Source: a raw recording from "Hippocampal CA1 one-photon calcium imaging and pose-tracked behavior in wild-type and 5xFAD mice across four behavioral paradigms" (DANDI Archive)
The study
A collection of 201 miniscope sessions from 47 mice in three kinds of open field and a contextual fear task, made for asking how CA1 cells represent place, movement, objects and context across days, genotypes and treatments.

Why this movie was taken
One recording of many, not chosen for its content. Wild-type male mouse H03, 6 months, moves freely in a 44 x 44 cm arena with four fixed objects, day 3 of 4. Dorsal CA1 is filmed through a GRIN lens; GCaMP6s brightens as calcium rises in active neurons. Left: fluorescence, fixed contrast. Right: local dF/F above each pixel's 30th percentile in this clip, diffuse background removed, black 0 to white +27.6%; field-wide changes show only on the left. Pixels 2.12 µm. 178 frames, about 0.34 s apart (10 raw frames averaged, so fast changes are blurred), 0 to 59.43 s, from 523 s into the session. Authors' motion-corrected video; lossy compression leaves blocky texture. The animal is not shown. Scored behaviour: mostly by the wall until 35.8 s; motionless 27.2-28.4 s; centre 35.8-47.0, 49.3-51.6, 56.8-59.4 s; fastest 2 s bin 46-48 s (12 cm/s); rearing (automatic) 39.8-40.4, 42.3-43.9, 51.2-51.9, 53.5-54.2, 59.3-59.4 s; object 2 at 55.4-56.3, 58.3-59.1 s.

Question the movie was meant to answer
Which cells change in calcium, when and where in the field, and does this relate to the mouse's position, movement, rearing or object visits?

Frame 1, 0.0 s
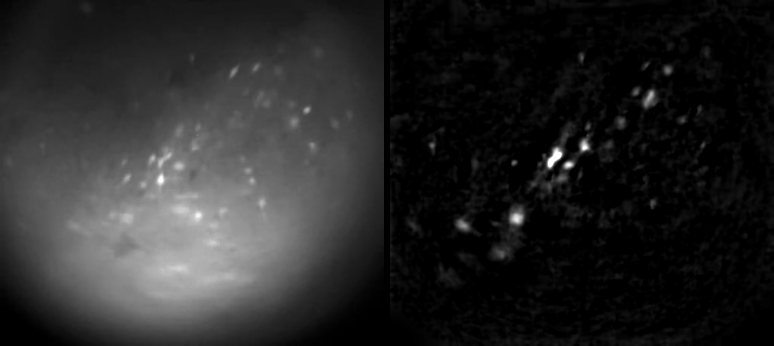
A sparse subset of CA1 neurons is already calcium-loaded as the clip opens, while the mouse is in its mostly wall-side period. When a pyramidal cell fires, especially in bursts, calcium enters through voltage-gated channels and binds GCaMP6s, whose fluorescence outlasts the spikes by a second or more; each bright soma therefore reports recent firing. In other CA1 recordings, many pyramidal cells fire in place fields, driven by entorhinal and CA3 input and kept sparse by interneuron inhibition, and neighbouring cells often code unrelated places. This session asks whether such cells follow position, speed, rearing or objects in a familiar arena.

At this moment the strongest dF/F comes from an elongated source in the central cell band, possibly two touching somata, with two smaller active cells beside it. Separate cells are active further along the band at both ends, so activity is distributed rather than one compact patch. Many somata bright in raw fluorescence show little dF/F, so they probably have high resting fluorescence or indicator expression rather than current firing. The hazy glow in the lower field is probably out-of-focus tissue and neuropil. A single frame cannot say whether the active cells are rising or decaying, nor tie them to place.

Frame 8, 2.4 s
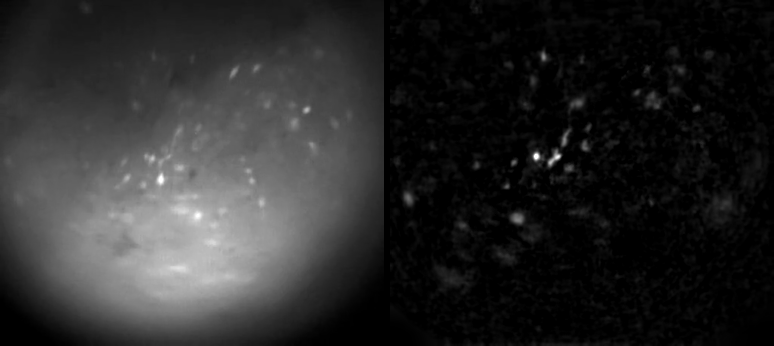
The group active at the start is falling quiet, and a few other cells take over. The elongated central source is already at its peak in the first frames and dims steadily with its two smaller neighbours, over a second or more. That is what GCaMP6s does as calcium is pumped out after firing stops. The larger active cell lower in the band fades more slowly, so it may have fired later or carry some residual spiking.

A thin elongated source touching the upper end of the central one brightens until 0.7 s and then fades. It rises while the adjoining half of the central source is already losing signal, so it is unlikely to be that cell's dendrite; it is more probably a neighbouring neuron lying along the same axis, which fits the first impression of several touching somata.

Two small cells to one side brighten by 0.7 s and fade. Between 2.0 and 2.4 s a compact cell beside the fading source switches on abruptly, suggesting a fresh burst. This turnover, including between close neighbours, would suit place-coded firing as the mouse moves, but no position trace tests that here.

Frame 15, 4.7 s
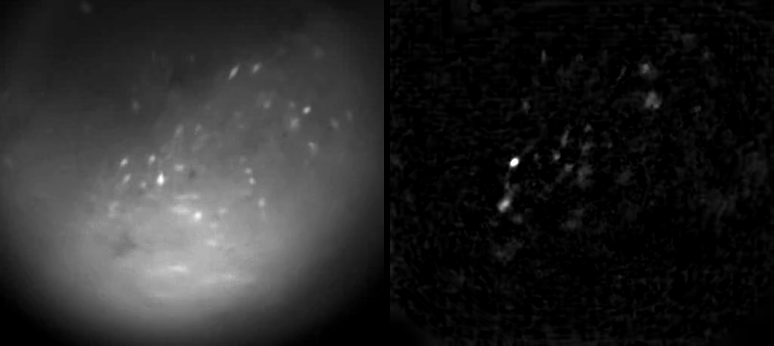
The earlier active set runs down, one of its members fires again, and a new pair of sources then switches on. The compact cell that had just lit beside the central source has lost about half its signal by 3.4 s and most of it by 4.4 s without a second rise, which fits a brief burst followed by calcium clearance. The central neurons and the slower cell lower in the band also fade. The small neighbour on the far side of the central source, active at the start, brightens a second time at 3.4 s and then declines, so it has probably fired a new burst.

Between 4.0 and 4.4 s a compact cell at the edge of the band, previously only modestly active, jumps to the strongest dF/F in the field, together with an elongated source just below it. Both remain bright at 4.7 s. They are probably two neurons sharing input, though a faint bridge between them leaves a soma and its process possible. No rearing or object visit is scored here, and mean speed is near zero from 4 to 6 s, so running is an unlikely trigger; place is untested.

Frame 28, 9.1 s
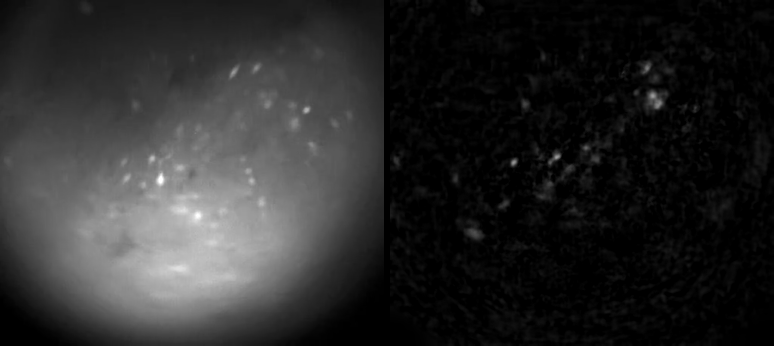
Activity passes from the compact/elongated pair to a group at the lower end of the band, then to the band's centre. The pair decays after 5.4 s, consistent with a burst that has ended. The compact cell is nearly dark by 8.4 s but brightens modestly again at 9.1 s, while its elongated partner stays faint; this favours two neurons over a soma and its process.

By 6.0 s a broad source and a smaller neighbour light at the lower end. At 6.7 s an elongated central source switches on strongly, with a cell beside it and weaker, hazy signal along the band. The haze is largely gone by 7.7 s, whereas the central source fades over about two seconds. A brief shared volley of input, recruiting a few cells strongly and many weakly, is one guess; a small focal shift could add to the haze.

Another neighbour peaks at 8.4 s, and the cluster at the upper end recovers by 9.1 s. No scored rear or object visit accompanies these changes.

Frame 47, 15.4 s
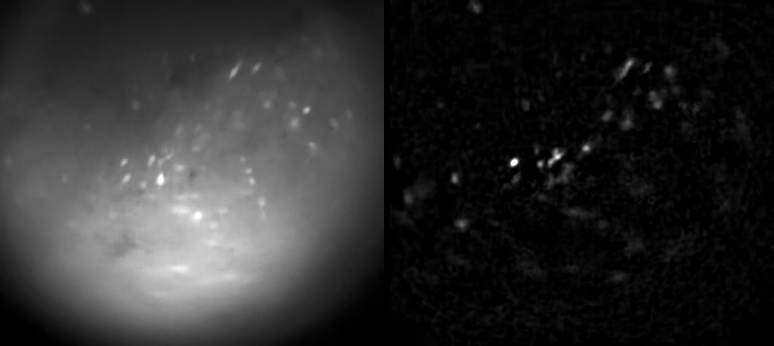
The central group fires together again, while one compact neighbour fires repeatedly and stays calcium-loaded. The compact cell recovering at 9.1 s rises strongly by 10.4 s, with faint thin lines leaving it that may be calcium-filled dendrites. Its raw signal decays by about a third, then climbs back abruptly at 12.8 s, so it has fired at least two separate bursts, perhaps because the mouse lingers in or recrosses its field. By 15.4 s it is still bright but has fallen to about half its peak.

Haze below the central group builds from 10.7 s, about a second before the elongated central pair and its neighbours switch on at 11.8 s. The neighbours and haze weaken first. Of the central pair, the upper half loses half its signal in about one second and the lower takes about two, so these are probably two neurons rather than one. The event resembles the one at 6.7 s, which favours recurrent shared input; the early haze may be neuropil or deeper cells active before the somata.

By 15.4 s an elongated source at the upper end and several weaker cells along the band brighten. The mouse is slow throughout (2-5 cm/s) with no scored rear or object visit, and without a position trace neither pattern can be assigned to place.

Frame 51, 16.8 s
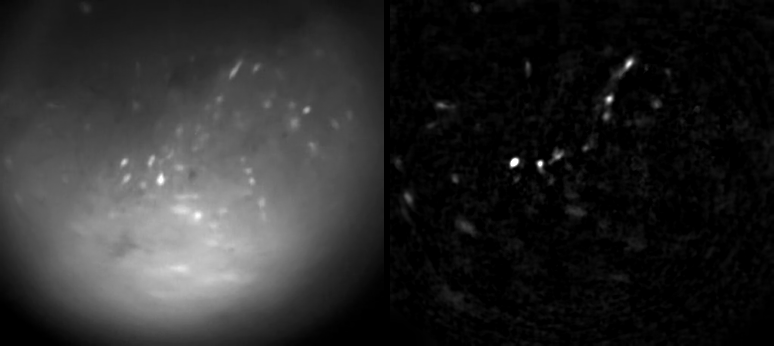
Firing narrows from many weakly active cells to a few strong ones. By 15.8 s a small cell between the long-active compact neighbour and the fading central group switches on, and so does another cell partway up the band; both stay bright through 16.8 s. The weaker cells beside the upper end and the central group lose signal over the same second, so their input was probably brief.

The compact neighbour, which had decayed to under half its peak, jumps again at 16.1 s in raw fluorescence. This third burst, nearly six seconds after the first, shows that renewed firing rather than slow indicator decay keeps it bright. The elongated source at the upper end gains calcium, and a faint strand now runs from it toward the newly active cell below. This could be a calcium-filled dendrite, or dimmer cells lying between them.

The diffuse raw fluorescence of the whole field has just swelled by about a sixth, peaking at 15.8 s, and it falls back by 16.8 s. The swell accompanies the fastest movement so far (5 cm/s, 14-16 s bin), so neuropil activity during locomotion is a reasonable guess, though blood flow or focus could contribute. No scored rear or object visit coincides.

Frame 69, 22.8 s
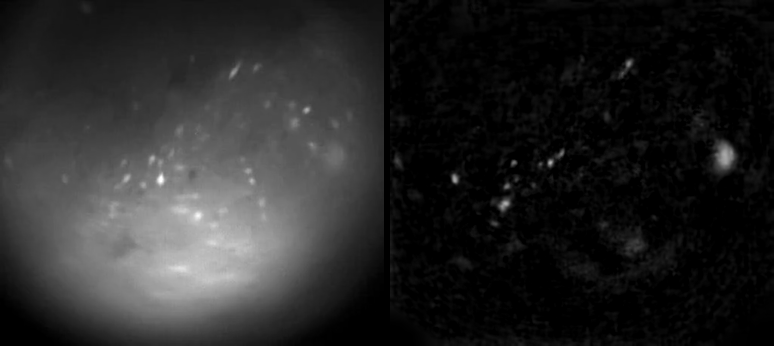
The long-active compact cell stops bursting, and firing passes to other CA1 neurons. Its raw signal declines smoothly from 16.8 s, halving in a little under four seconds, with no further burst; at 20.8 s it is still visible, and it is faint by 22.5 s. That is ordinary calcium clearance after the last burst. The upper of the two central neurons peaks around 18.8 s while the lower is dark, and the lower switches on abruptly at 20.8 s as the upper fades, so the two fire independently. A lower-end group then peaks at 21.5 s, while a lone cell beyond it brightens. At the upper end, the strand fades with the elongated source while the cell below stays bright, so that cell is probably a separate neuron.

Two smooth sources, each several somata wide, also appear. One rises in the hazy tissue below the band between 18.5 and 19.5 s and persists. The other, near the far edge, is absent at 20.8 s, clear at 22.2 s and strong by 22.8 s. Both are probably active cells out of focus, though astrocytes or the start of a spreading calcium event are possible. No scored rear or object visit explains these changes.

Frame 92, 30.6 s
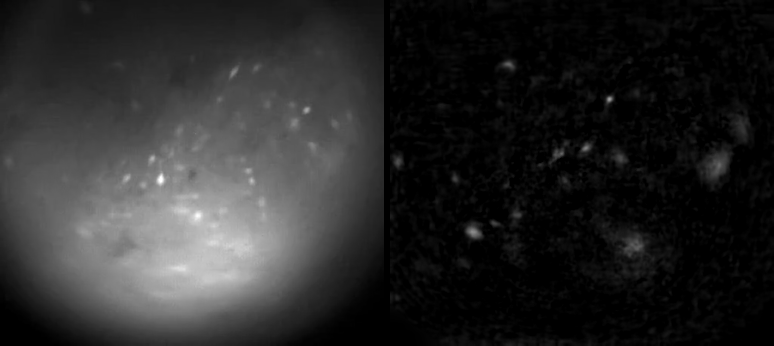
Most of the CA1 cell band falls quiet around the mouse's brief stop (27.2-28.4 s), while one lower-end neuron fires strongly. The earlier central and lower-end groups run down by 26.9 s, after two cells outside the band light briefly at 25.5 s. The field's diffuse fluorescence also sinks, reaching its minimum for this interval during the stop, which fits less neuropil activity at rest. The lower-end neuron is already active at 26.9 s, is brightest at 27.9 s with haze beside it, then decays. Its rise precedes the scored stop, so immobility alone is a weak explanation. In other recordings, place firing drops at rest, but one pause cannot test that here.

At 29.2 s a cell higher in the band lights with a thin tail, probably a dendrite; by 30.6 s it dims as central cells recover.

The broad far-edge source halves in about four seconds. Beside it a second smooth source appears during the stop, from 27.9 s, and a patch just below it brightens at 29.5-30.2 s. The smooth source below the band also climbs again, from 26.5 to 29.2 s. The far-edge decay is only slightly longer than that of the brightest somata, and its onset took about a second, so out-of-focus neurons remain at least as likely as astrocytes. No wave travels between these patches.

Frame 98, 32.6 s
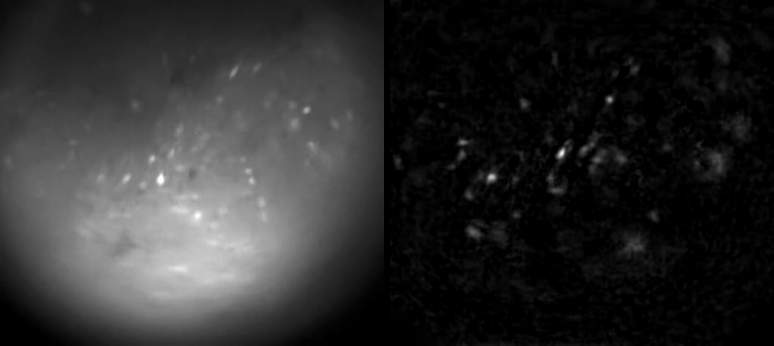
Active firing returns to the central CA1 band and then recruits a new group toward its lower end. One lobe of a central pair switches on at 30.9 s and fades from 31.6 s, while the lobe touching it below rises and is strongest at 32.6 s. A soma and its dendrite would usually rise and fall together, so these are probably two neighbouring neurons firing in turn. The first lobe lies where the thin source brightened beside the central group at 0.7 s, and the second matches the upper of the two central neurons, so the independence seen then is repeated here.

An adjacent central cell loses signal as weaker neighbours join. By 32.2 s a compact cell further down the band lights, and it brightens sharply by 32.6 s with several fainter cells around it, as the lower-end cell beyond them declines. Such handover would suit a mouse crossing successive place fields, but no position trace tests this, and no rear or object visit is scored.

The smooth far-edge sources keep fading, and a faint third appears above them by 32.2 s; their cell type remains uncertain.

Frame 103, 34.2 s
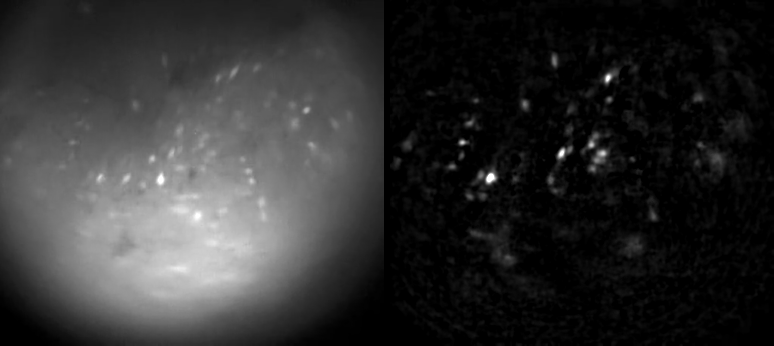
CA1 activity now accumulates across the band rather than passing on, so several separate groups are calcium-loaded at once. The compact cell partway down peaks at 33.2 s and has lost about a fifth of its raw signal by 34.2 s, as expected for one strong burst being cleared. A cell near the upper end switches on from 33.2 s and is strong by 33.6 s. The lower central lobe stays bright throughout, so my handover description fits these cells poorly; their activity overlaps.

Beside the centre, diffuse signal sharpens into several small bright somata by 33.6 s, so some of that haze probably came from neurons starting to fire together. A faint curved strand below the central lobe could be its process or dim neighbours.

The recruitment comes as the mouse picks up speed after about ten slow seconds (1 to 6 cm/s between the 28-30 and 32-34 s bins), and the diffuse fluorescence of the whole field climbs by about a sixth from 31 to 34.2 s. A movement-related rise in excitatory drive and neuropil activity is a plausible link, though blood flow and focus also affect diffuse light. The lower-end source seen at 32.6 s fades, as does the third far-edge source. No rear or object contact is scored.

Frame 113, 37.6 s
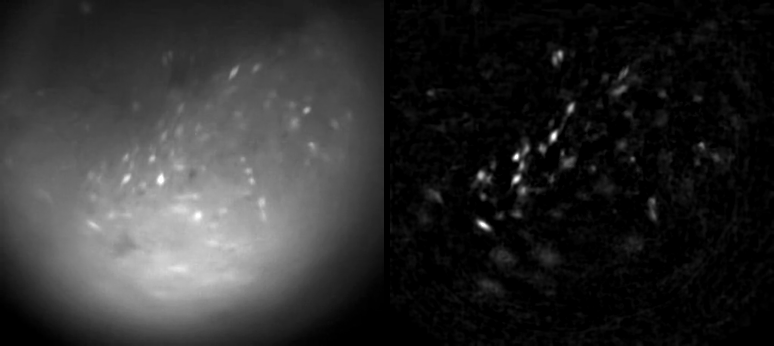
The active ensemble turns over around the mouse's move from the wall to the centre (scored from 35.8 s), but the change begins before the crossing. By 34.9 s two aligned central somata switch on, joined by thin strands, while the cluster beside them loses signal. An elongated neuron at the lower end also lights and stays strong from 35.3 s. The previously strong compact cell, the lower central lobe and the upper-end cell then decay. Diffuse fluorescence peaks at the same moment, and the mouse is at its fastest so far (8 cm/s, 34-36 s bin), so the turnover coincides more closely with running than with the zone boundary.

A second group between these sources, faint at 35.9 s, rises by 36.6 s and largely holds through 37.6 s. This later recruitment could reflect place fields toward the centre or changed movement, but one crossing cannot separate them.

The strands are probably calcium-filled dendrites running along a shared axis. The one beyond the upper soma fades while the soma stays bright, as expected if thin processes clear calcium faster. A small focal shift might contribute to the abrupt first change, but hardly to such staggered rises.

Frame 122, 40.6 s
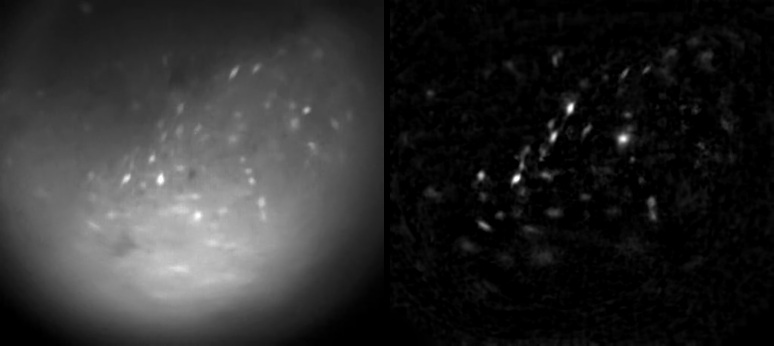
A new CA1 neuron fires strongly beside the central band around the first scored rear (39.8-40.4 s), while most of the ensemble from the crossing runs down. It shows only a diffuse patch at 39.6 s, then a bright compact soma by 40.0 s that is still bright at 40.6 s; its halo is probably scattered light or nearby processes. The main rise therefore falls at the start of the rear, but because the patch may begin just before, it could reflect preparation, posture or place in the centre, and one rear cannot separate these.

The central chain barely changes until 38.9 s. The upper of the two aligned somata then brightens by 39.6 s, while the lower dims afterwards, so each neuron has its own firing despite the shared axis. The bright soma further down holds its signal, suggesting repeated firing, whereas a compact neighbour and the elongated lower-end cell decay.

The smooth far-edge sources keep fading slowly, with no visible response to the rear.

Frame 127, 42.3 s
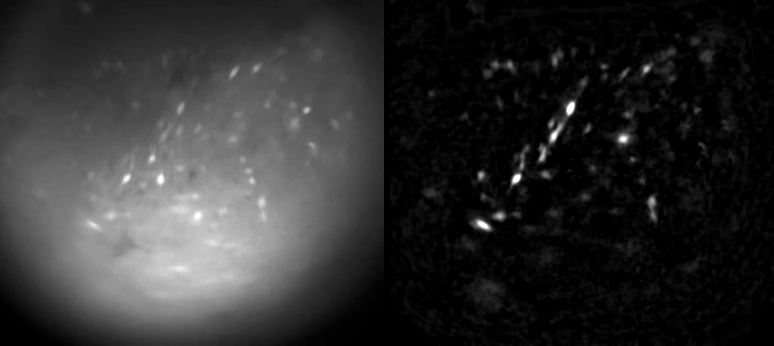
Between the two rears (the first ended at 40.4 s, the next is scored from 42.3 s), CA1 neurons along the band fire again in the arena centre. The elongated lower-end neuron, which had been decaying, is faint at 41.0 s, rises from 41.3 s and is very bright by 42.0 s, so it probably fired a second burst. The lower aligned soma, dimming since the first rear, recovers in step with it at 41.3-41.6 s, which suggests shared input. These rises fall outside either scored rear, which argues against a simple rearing response; place remains possible, and speed is low (2 cm/s).

The upper aligned soma also gains signal, and the strand joining it to its partner thickens by 42.0 s, with a fainter extension beyond it. Calcium probably fills their dendrites again, although dim neighbours or a small focal shift could contribute. A few small cells outside the band brighten from 41.6 s.

The compact cell active around the first rear decays until 41.6 s, then regains about a sixth of its signal at 42.0 s, just before the second rear is scored. A small extra burst or the shared rise of its surroundings could explain this. A broad, faint source below the band appears from about 41.3 s, probably out of focus.

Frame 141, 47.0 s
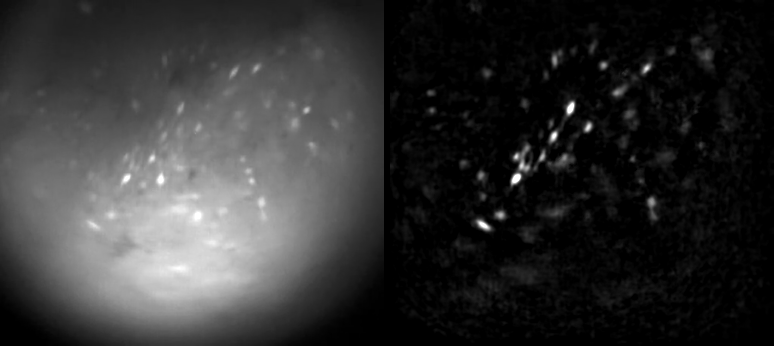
The central CA1 ensemble dips around the end of the second rear (42.3-43.9 s), fires again, then recruits neighbours as the mouse speeds up. The compact cell linked to the first rear adds nothing further once this rear is under way: it stays bright to 43.0 s, shrinks to a diffuse patch by 44.7 s and is almost gone by 47.0 s. This weakens a rearing role; place or brief bursts fit better.

The lower aligned soma and its connecting strand dim by 44.3 s with the elongated lower-end neuron and brighten together by 45.0-45.3 s, while the upper soma stays bright. The slow decline and abrupt return are the shape of calcium clearance followed by a new burst, and the same cells recovered together at 41.3 s, so shared input is the better explanation. Steady bright cells elsewhere lose a few per cent of contrast at 44.3-44.7 s, so a slight focal shift probably adds to it.

By 46.0-46.3 s several small cells light beside the strong soma further down the band and keep gaining signal, as a compact cell across the chain brightens through 47.0 s. Diffuse fluorescence rises by about a tenth between 45.3 and 47.0 s. This recruitment accompanies the fastest running (46-48 s bin), so speed input or new place fields are both plausible.

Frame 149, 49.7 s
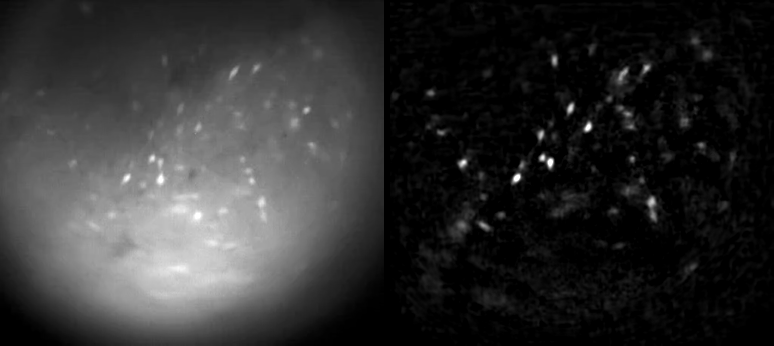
CA1 firing changes hands as the mouse briefly leaves the centre (47.0-49.3 s), with some cells running down while others start. A compact neuron beside the chain switches on sharply by 47.3 s, holds its signal and is rising again by 49.7 s, and a small neighbour next to it also strengthens. It lies where the lower of the early central pair fired, and it had shown no burst since then; its return as the mouse regains the wall, where the earlier bursts occurred, would suit a place field, but its renewed rise in the centre at 49.7 s does not.

The lower aligned soma fades steadily as a cell beside it brightens. The small group near the strong soma and the elongated lower-end neuron also decay, as expected when firing stops and calcium is cleared. The strand between the aligned somata goes by 48.0 s, before the somata do, which suits a thin dendrite.

An elongated upper-end cell emerges from haze after 48.0 s, and a lone cell outside the band jumps between 48.7 and 49.4 s, around the return to the centre. Diffuse fluorescence peaks at 48.7 s, just after the fastest running, yet close neighbours change in opposite directions, so a uniform speed drive cannot explain them; place or direction coding fits better, though untested. Haze at the lower end around 48.3-48.7 s could be neuropil activity or a focal shift.

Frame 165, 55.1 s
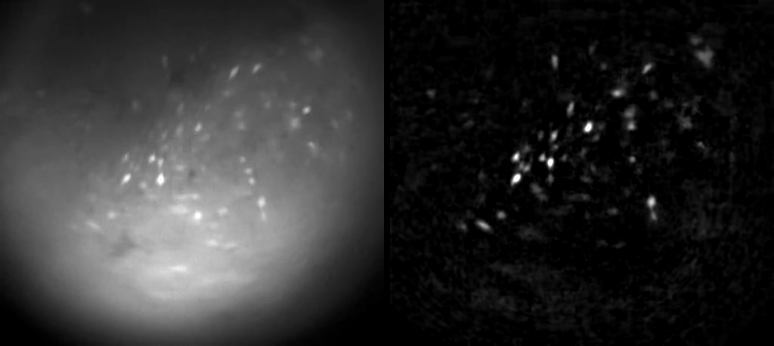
A few CA1 neurons hold their calcium as the mouse leaves the centre (51.6 s) and rears twice, while others around them turn over. Three bright somata in the central band persist throughout, so they probably keep firing, and neither the change of zone nor either rear switches them off. One of them, the returned lower central neuron, does so in steps, with fresh rises at 49.7-50.4 and 54.4 s between declines.

The lone cell outside the band runs down by 53.4 s. A lower-end neuron emerges sharply from haze by 50.7 s, before the first rear, then decays. A source just below the centre lights during that rear (51.2-51.9 s), rising from 51.4 s to a peak at 52.0 s, but it only decays through the second (53.5-54.2 s), so it gives no consistent rearing response.

Between 54.1 and 55.1 s, a compact cell beside the lowest of the three somata rises strongly, another lights toward the upper end, and the elongated lower-end neuron recovers. These rises precede scored contact with object 2 (55.4 s); approach, place or chance timing could explain them.

A smooth source near the far edge waxes and wanes over a second or two and is brightest near 55.1 s; its cell type is still uncertain.

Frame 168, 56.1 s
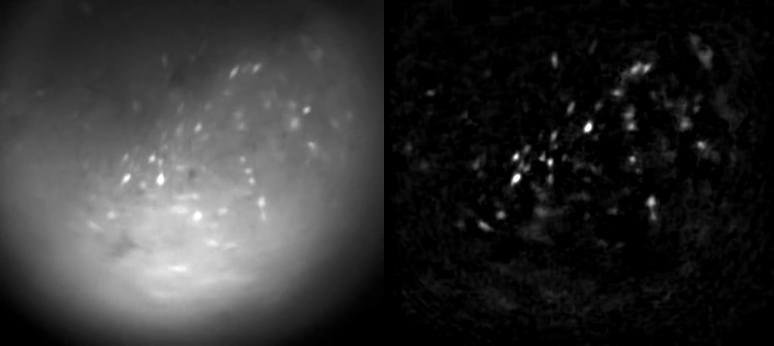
The mouse's scored visit to object 2 (from 55.4 s) brings a selective change in CA1, not a general rise. At the upper end of the band, a neuron beside an already active cell shows faint signal by 55.7 s and a distinct bright soma by 56.1 s, between two cells with high resting fluorescence. Its rise follows the scored contact, so object-related firing is possible. Place, head direction or slowing would fit equally well, and the second visit at 58.3 s is a useful test. A second cell, beside the central band, just becomes visible at 56.1 s, and one near the far edge gains steadily from before contact, so the upper-end neuron is not alone in changing.

Meanwhile a small central soma loses about a third of its signal over the second, and the elongated lower-end neuron dims slightly. Both were active before contact, so any part they played in the approach has probably ended, leaving GCaMP6s to follow calcium clearance. Two other strong somata along the band hold their signal, suggesting that continued firing spans approach and contact.

A diffuse patch below the centre strengthens by 56.1 s; it could be neuropil, out-of-focus cells or a slight focal shift.

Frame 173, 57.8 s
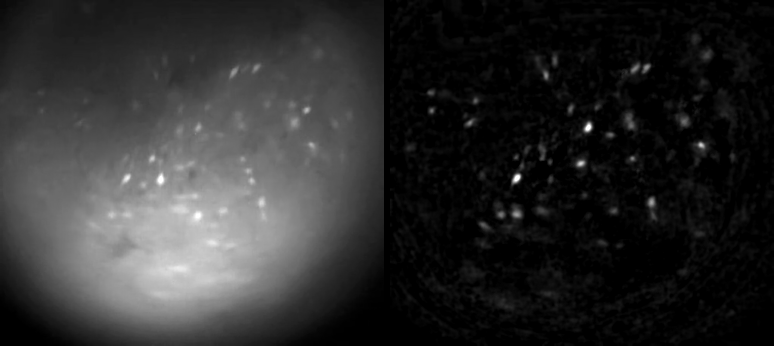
CA1 firing shifts to new cells as the mouse leaves object 2 (contact ends at 56.3 s) and enters the centre (56.8 s). A cell beside the central band, first visible at 56.1 s, is well up by 56.4 s and strongest at 57.4 s, and a lower-end neuron emerges next to an already active one from 56.7 s. Both begin before the scored centre entry, and the first begins while the mouse is still at the object, so the zone boundary itself is an unlikely trigger. A pair outside the band and an elongated cell near its upper end follow by 57.4 s. These staggered rises would suit successive place fields, or a changing heading or speed.

The neuron that lit during contact dims a little but outlasts the visit by about 1.5 s, which GCaMP6s decay or continued firing could explain. The compact cell beside the lowest strong soma and the small central soma run down, whereas two strong band somata stay bright, so they probably keep firing across the transition.

The smooth far-edge source falls back within two seconds, as in its earlier fluctuations, leaving its cell type unresolved.

